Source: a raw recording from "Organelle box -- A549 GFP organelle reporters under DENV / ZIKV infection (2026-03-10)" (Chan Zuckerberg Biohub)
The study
Live A549 human lung adenocarcinoma cells, each well carrying one GFP-tagged marker (NPM1, H2BC21, ACTB, SLC3A2 or G3BP1), were imaged in 3D every 6 h on a spinning-disk confocal in two uninfected wells, one Dengue-infected well and one Zika-infected well per marker.

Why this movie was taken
It is one field of an uninfected control well (B4), for comparison with infected wells carrying the same marker. Left panel: GFP-tagged SLC3A2, a plasma membrane marker, as a maximum projection that may not span the whole cell depth, shown with gamma 0.7; the brightest parts can saturate. Right panel: label-free phase of the same field, one plane. Only 4 frames, at 0, 6, 12 and 18 h after the first frame; in infected wells filming began a few hours after virus was added. Scale 0.353 µm per pixel. Cells can move, divide or detach unseen between frames. No correction for bleaching, drift or focus was added. Nobody chose this field for what it shows, and it may be uneventful.

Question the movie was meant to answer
Without virus, how do cell number, shape and arrangement and the SLC3A2 signal compare from frame to frame over 18 h, if they change at all?

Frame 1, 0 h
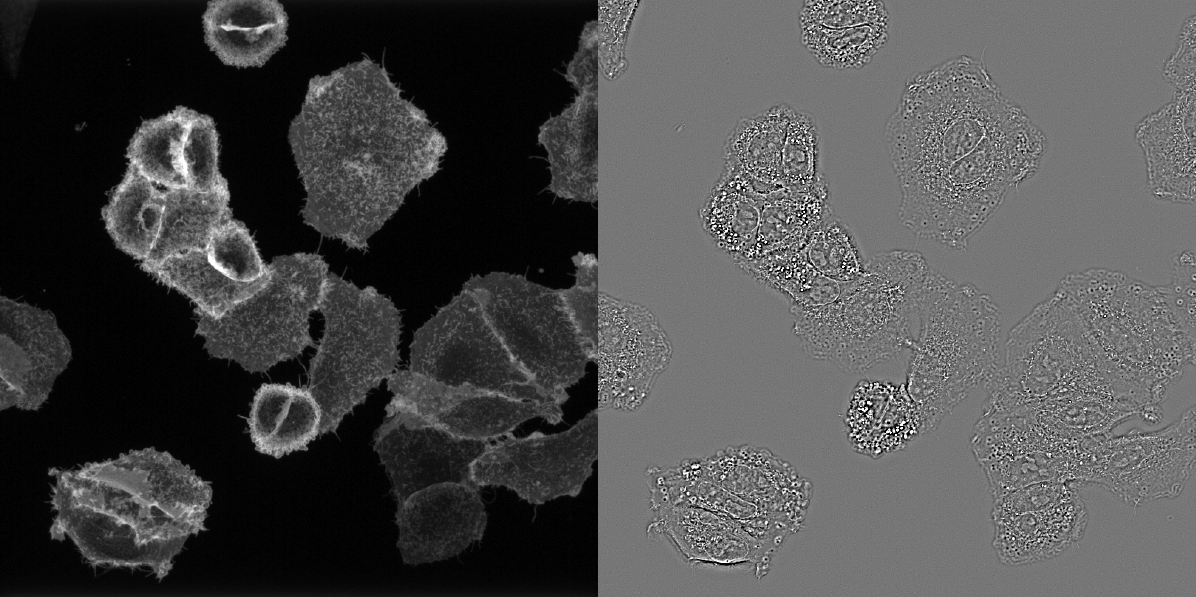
These A549 lung carcinoma cells carry GFP on SLC3A2 (CD98hc), the single-pass glycoprotein that pairs with light chains such as LAT1 and xCT and holds these amino-acid exchangers at the plasma membrane. From other work, it also binds β1 integrins, linking nutrient uptake to adhesion and spreading. Without virus, this well shows how much growth, movement and membrane remodelling alone change cells over 18 h.

The culture is subconfluent, with cells in small epithelial islands, in pairs or alone, and ample free substrate. SLC3A2 outlines the cell surfaces, as expected for a mainly surface-resident protein. Broad, thin cells show it as short, worm-like ridges, probably microvilli or small folds, and fine filopodia or retraction fibres fringe their edges. Compact cells have bright rims and brighter contacts, where two membranes meet and upright walls stack in the projection, so their brightness need not mean more protein per area. Their dark centres probably reflect tops lying outside the projected depth.

Two small rounded units are each split by a straight SLC3A2-rich partition. They are probably daughter pairs that have not yet respread, though tightly adhering neighbours would look similar. A small membrane ring within one island cell could be a vacuole or a surface infolding.

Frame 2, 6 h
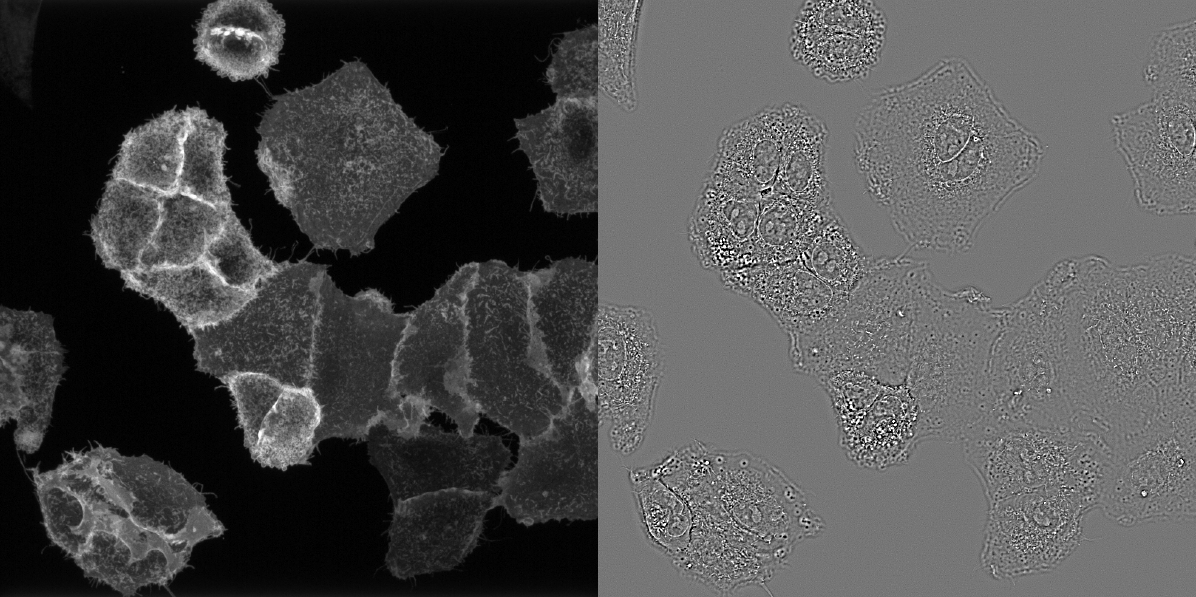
Uninfected cells spread and joined into a more continuous epithelial sheet. The two thin cells beside the compact island closed the gap between them, extending a short contact and a few fine processes into one SLC3A2-lined border about 40 µm long. The second thin cell, which at 0 h only touched the neighbouring group at a corner, now shares a border of roughly 30 µm with it. Actin-driven protrusion followed by cadherin adhesion is the likely mechanism, though neither is labelled here.

The small round pair below them flattened into two distinct, unequal cells that still adhere, and their joint footprint grew by about half. The upper pair stayed round; since daughters usually respread within an hour or two, recent division now explains it less well. In the island, most dark centres filled with SLC3A2 texture, probably because flattening brought cell tops into the projection, though a focus shift could contribute. The membrane ring is gone, so it was transient.

The large solitary cell appears binucleate, with two nuclei and no membrane partition. Its ridge-rich margin switched to the opposite side, suggesting that its ruffling edge changed.

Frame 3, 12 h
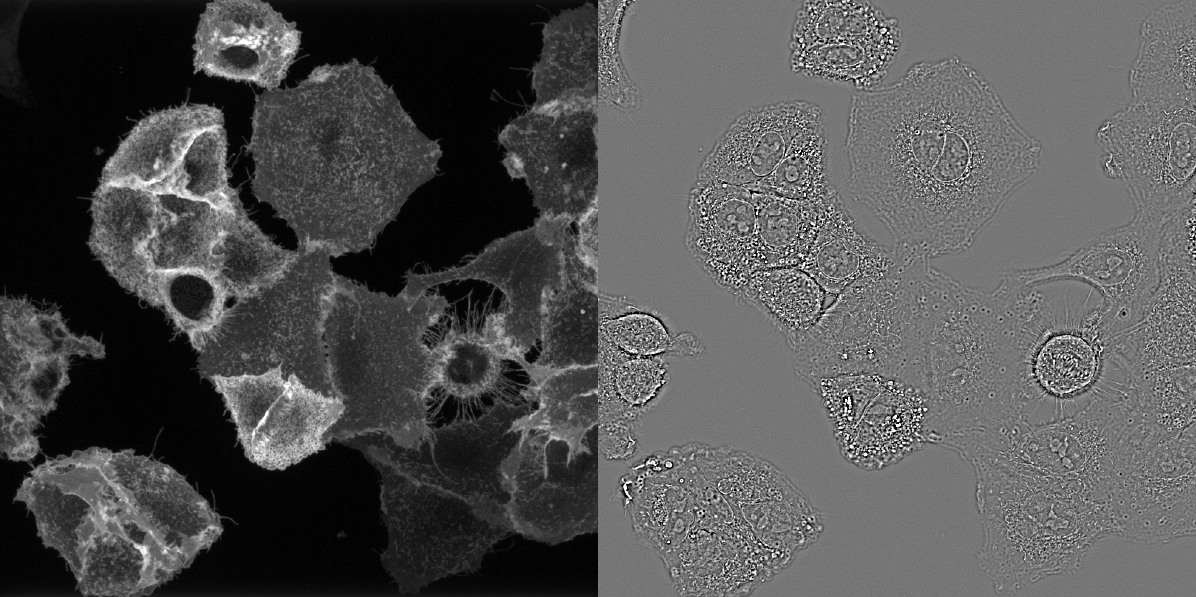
One sheet cell has probably entered mitosis. It has rounded into a smooth, refractile sphere about 22 µm across, joined to its neighbours by a halo of SLC3A2-lined retraction fibres, and gaps have opened around it. In other cells, mitotic rounding combines adhesion disassembly with cortical tension and osmotic swelling, while the fibres keep the cell loosely anchored (PMC7423972). Detachment or early death is possible, but there is no blebbing. The dark centre is probably a tall top outside the projection, not lost SLC3A2. A neighbour stretches a long arm around the gap.

A lower island cell also rounded and no longer shows the nuclear outline and nucleoli that its neighbours keep, so it too has probably entered mitosis. At the left edge, two rounded, refractile units lie side by side. They could be new daughters, but an overlap patch and a membrane line at this edge at 0 h suggest more than one cell was already there, so two neighbours rounding is also possible.

The upper pair begins to spread: it has lost its round outline and its footprint has grown by about a third since 6 h, though it is still compact. The binucleate cell kept both nuclei but now touches the sheet, so it is no longer solitary; its ridge-rich margin has shrunk to a small patch. Growth and contact remodelling thus reshape this culture without virus.

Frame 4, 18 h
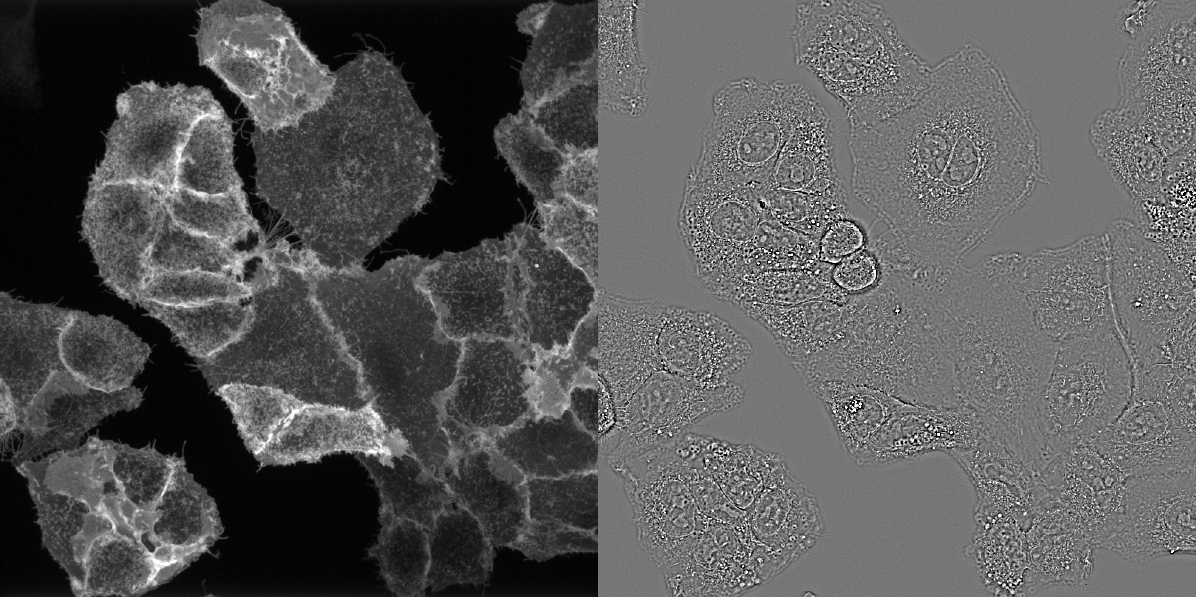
Division and respreading now dominate this uninfected culture. Beside the island, two refractile spheres, each about 14 µm across, lie pressed together where its outermost cell had been. They are probably daughters just after cytokinesis, still anchored by a fan of SLC3A2-lined fibres reaching toward the binucleate cell. Two rounded dying cells are less likely, as they look smooth and paired.

The island cell that had rounded by 12 h is replaced by two flatter cells sharing a long SLC3A2-rich border, which supports division. Two nuclei separated by a membrane border also lie where the central island cell had one, so the island has gone from six cells to nine, as three divisions would give. At the lower edge of the sheet, four smaller cells fill the footprint of two broad ones, probably two more unseen divisions, although cells could have moved in. The probable mitotic sphere is gone and polygonal cells fill its gaps. This fits completed division and restored adhesion, though its daughters cannot be identified with certainty.

The left-edge pair has flattened, while another refractile cell has rounded at the field edge. The upper pair made its largest spread, enlarging its footprint by more than half to form a broad contact with the binucleate cell, which keeps two nuclei without dividing. Over 18 h, cell-covered area rose from about 40% to 67% of the field and membrane borders multiplied. SLC3A2 stayed mainly at the surface, and its brightness diverged between cells: it rose in both small pairs as they flattened and fell slightly in the binucleate cell.

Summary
A549 cells carry SLC3A2 at the plasma membrane, where it is known to hold amino-acid exchangers and bind β1 integrins (PMC10562705), so the tag shows cell surfaces and contacts as the cells grow. At 0 h small islands, pairs and single cells had ample free substrate. By 6 h neighbouring cells had spread and sealed gaps with long SLC3A2-lined borders, probably through actin-driven protrusion and cadherin adhesion, neither of which is labelled. At 12 h one sheet cell had become a refractile sphere tethered by retraction fibres, probably in mitosis, and an island cell had also rounded. By 18 h two flatter cells replaced that island cell, two joined spheres beside the island looked like new daughters, the central island cell's place held two cells, and four smaller cells filled the footprint of two at the sheet's lower edge. The upper round pair stayed round to 6 h, began to spread by 12 h and spread most between 12 and 18 h, when it made a broad contact with the large binucleate cell. Growth, rounding, respreading and adhesion together packed the culture more tightly.

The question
The movie answers it partly. Without virus, cell number rises: the island goes from six cells at 0, 6 and 12 h to nine at 18 h, and the lower-left cluster goes from about three visible nuclei to five. Cells cover about 40, 50, 57 and 67% of the field at the four times, so spreading and growth continue throughout; two other uninfected fields, one from another well, also filled in. Gap closure shows best between 0 and 6 h, rounding at 12 h, and probable daughters and tighter packing at 18 h. SLC3A2 stays mainly at the surface in every frame and its borders multiply. Its brightness has no trend shared by all cells: it rises in the two small pairs and falls slightly in the binucleate cell. Cell height, saturation, focus and bleaching prevent measuring protein amount. Six-hour gaps hide divisions and exact lineages, and cells may cross the field edge, so one field gives no reliable growth rate.

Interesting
1. Neighbouring cells keep different SLC3A2 brightness. The small pair below the sheet is about 1.5 times as bright as an adjoining broad cell at 0 h and about twice as bright at 18 h, although its footprint more than doubles. Inherited expression, denser surface folds, or cell tops entering the projection as the pair flattens could explain this; the difference is clear, its cause uncertain. Full-depth stacks with surface antibody staining, normalised to a membrane dye, would separate them.

2. The large cell keeps two nuclei in all four frames without dividing. Failed cytokinesis followed by arrest is possible, as is fusion or simply a long cycle. I am fairly sure of the two nuclei, but not of arrest. Longer filming with a FUCCI reporter and p53/p21 staining would test it.

3. Smooth, bright SLC3A2 patches lie between cells of the lower-left cluster at every time point, changing shape. They may be overlapping lamellae, whose stacked membranes brighten the projection; confidence is moderate. Side views of the stacks and mosaic two-colour membrane labels would show whether two cells overlap there.

